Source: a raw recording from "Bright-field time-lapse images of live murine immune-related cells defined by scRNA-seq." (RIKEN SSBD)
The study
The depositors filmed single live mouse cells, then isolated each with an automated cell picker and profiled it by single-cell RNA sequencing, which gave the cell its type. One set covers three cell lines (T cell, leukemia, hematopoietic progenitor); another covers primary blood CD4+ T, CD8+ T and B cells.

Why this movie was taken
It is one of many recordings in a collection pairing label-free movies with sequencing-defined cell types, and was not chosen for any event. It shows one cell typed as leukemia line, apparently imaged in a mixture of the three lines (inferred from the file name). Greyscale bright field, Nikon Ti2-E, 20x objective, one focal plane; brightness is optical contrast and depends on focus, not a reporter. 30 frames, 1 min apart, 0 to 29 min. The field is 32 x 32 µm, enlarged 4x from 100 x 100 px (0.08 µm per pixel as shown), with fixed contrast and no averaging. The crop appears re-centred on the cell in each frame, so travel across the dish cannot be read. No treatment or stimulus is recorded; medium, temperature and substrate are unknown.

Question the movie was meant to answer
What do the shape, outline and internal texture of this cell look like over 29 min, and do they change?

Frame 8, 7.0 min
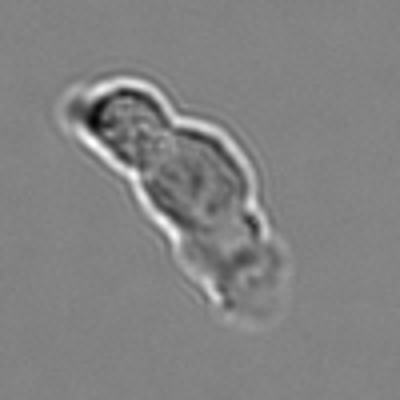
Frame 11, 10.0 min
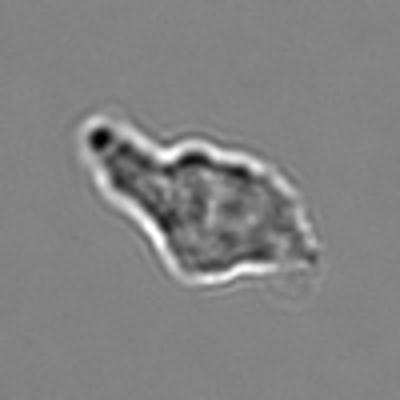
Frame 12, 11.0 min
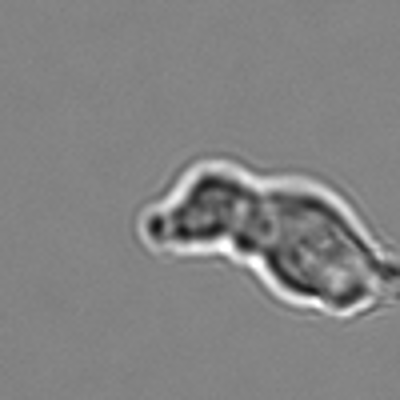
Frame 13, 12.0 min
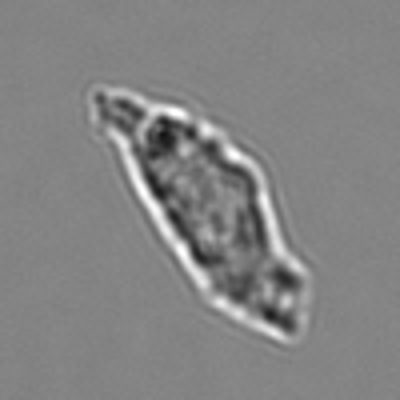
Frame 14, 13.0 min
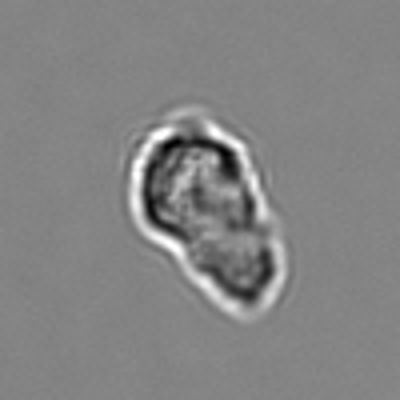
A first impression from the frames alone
Recurrent constriction rings that relax, one of them nearly fixed to the dish while the cell passes through. Seen: a waist forms and relaxes repeatedly (5-8, 11, 13, 18-21, 23, 25-27 min). From 25 to 26 min it shifts no more than about 2 µm while the part behind shortens (about 12 to 7 µm) and the part ahead grows (about 7 to 10 µm). At 20-21 min a waist instead moves back with the cell. Known: constriction rings occur in crawling lymphocytes, so the structure itself is not new. Inference: the cell may use two modes, a ring anchored in the dish frame that passes cytoplasm forward, and an unanchored ring that only squeezes contents. Only the anchored mode should give traction, which could explain why some pinches accompany advance and others a slip. One-minute sampling cannot show whether a waist is the same ring.

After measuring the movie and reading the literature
One cell's pinches mostly not anchored to dish
One fast-crawling mouse leukemia cell repeatedly pinches in the middle; using faint background texture to recover dish position, one shallow pinch stayed roughly in place for a single minute while the cell moved on, but the clearest one travelled with the cell, so two separate modes are not shown.

First, what could not be tested: at one frame per minute and without a myosin or adhesion marker, neither the identity of a waist between frames, nor contraction, nor traction can be established. One bright-field plane also cannot show that a two-sided waist is a closed ring.

What is seen: this one leukemia-line cell crawls at a median 9.6 um/min and pinches repeatedly; 4 of 30 frames show clear two-sided waists of about 4-5 um, and several others weaker or one-sided ones.

Because the crop is re-centred on the cell, anchoring cannot be read from it directly. Faint background texture restores the dish frame within 0-11 and 12-29 min, supported by a cross-movie null, a still control cell and co-registering debris.

For the single interval 25 to 26 min the first reader's numbers hold along the travel axis: the narrowest point moves 0.3-0.8 um in the dish and about 3-3.6 um in the cell, while the part behind shortens from about 12 to 8 um and the part ahead grows from about 6.5 to 9 um. This favours a dish-fixed narrowing. Against it, the later waist is a shoulder 0.1-0.2 um deep, the midpoint between the flanking notches moves 2.3 um in either frame with no growth ahead, automatic detectors do not find a waist in both frames, and a minute later the waist is 8-10 um away.

The clearest waist, at 7 to 8 min, keeps its place in the cell within 0.2-0.5 um while the cell slides back 4.9 um. Two other consecutive pairs, both with doubtful waists, are fixed in neither frame (4.9/4.9 and 5.1/4.6 um). Thus 0 of 3 automatic pairs are dish-fixed. Indentations reappear at a dish spot no more than chance (7% against 9%), and in the cell only slightly more (26% against 20%).

In other movies, waists or necks appear in 3 of 5, all leukemia, and in neither of two rounded cells. Against my reading, a rear neck in plate13_76 sits closer to the dish than to the cell in 6 of 14 pairs, 3 of them within 2.5 um. It looks like a parked rear knob without flow through it, by eye only, and the detector over-fires there.

Dictyostelium work that I opened already describes features fixed to the substrate when adhered and moving when not, and projections that the cell passes. Stationary lymphocyte rings are recalled only. The squeezing is real and ordinary; two modes in this cell rest on one interval each and remain unproven.

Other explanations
1. Two modes, dish-anchored ring giving traction and unanchored ring that only squeezes. For: 25->26 axial profile (1 interval); slip with a carried-back waist at 7->8; parked neck in plate13_76. Against: 0 of 3 automatic pairs dish-fixed, frame 27 waist a shoulder, notch-pair measure equivocal, lost by 27 min, chance-level notch reappearance. About 15%.
2. For the 25->26 interval alone, coincidence: the old neck fills and a new notch forms by the lamella. For: upper frame 27 notch lies at the lamella edge. Against: the axial profile. About 50% for that interval; belongs under the best explanation.
3. Weakly attached cell turned or shifted by flow, or lobes leaving focus, giving apparent necks. For: focus changes at 18 min, backward slips (about 13 um at 6->7 min, 5 um at 7->8). Against: sharp two-sided halos at frames 9, 21, 28. About 15%.
4. Registration artefact: rejected.

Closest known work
Nearest, PMC3305346 (opened in passages): Dictyostelium curvature peaks are stationary on the substrate when adhered and move relative to it when not. Same: anchored versus unanchored shape features. Differs: side bumps, not waists; amoeba; 4 s sampling.
PMC3770602 (opened in passages): lateral projections stay fixed to substratum or medium as the amoeba advances. Differs: projection, not constriction.
PMC12148041 (opened in passages): actomyosin waves and belt-like squeezing in swimming Drosophila fat body cells. Differs: in vivo, huge cells.
PMC11068741 (opened in passages): THP-1 movement correlates with rear myosin contraction in channels; no fixed ring seen in the passages.
PMC9337749 (opened in passages): bleb review, context. PMC4749172 (opened): nothing on rings in the passages found.
PMC8253594, PMC12849310: abstracts only.
Recalled, not opened: classic lymphocyte constriction rings that stay put while the cell passes through.
Left as new: only a possible switch between the two behaviours within one leukemia cell, which is not demonstrated.

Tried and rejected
Principal-axis slicing with a halo-inclusive mask missed waists visible by eye, so its null was discarded; halo peeled instead. Raw-crop positions rejected because of re-centring. Adjacent-pair registration failed for large jumps; all-pairs consensus used. The notch-pair in frames 26-27 was chosen by hand among several, so it is weak. The detector over-fires on lamella folds in plate13_76. Speed against anchoring could not be correlated: too few clear pairs. Averaging or projection cannot have made the waists: single frames, one plane, none dropped; re-centring can fake anchoring and was removed; cropping cuts frames 12, 21 and 28, so frame 21 lengths and centroid are biased. One plane cannot prove a closed ring.

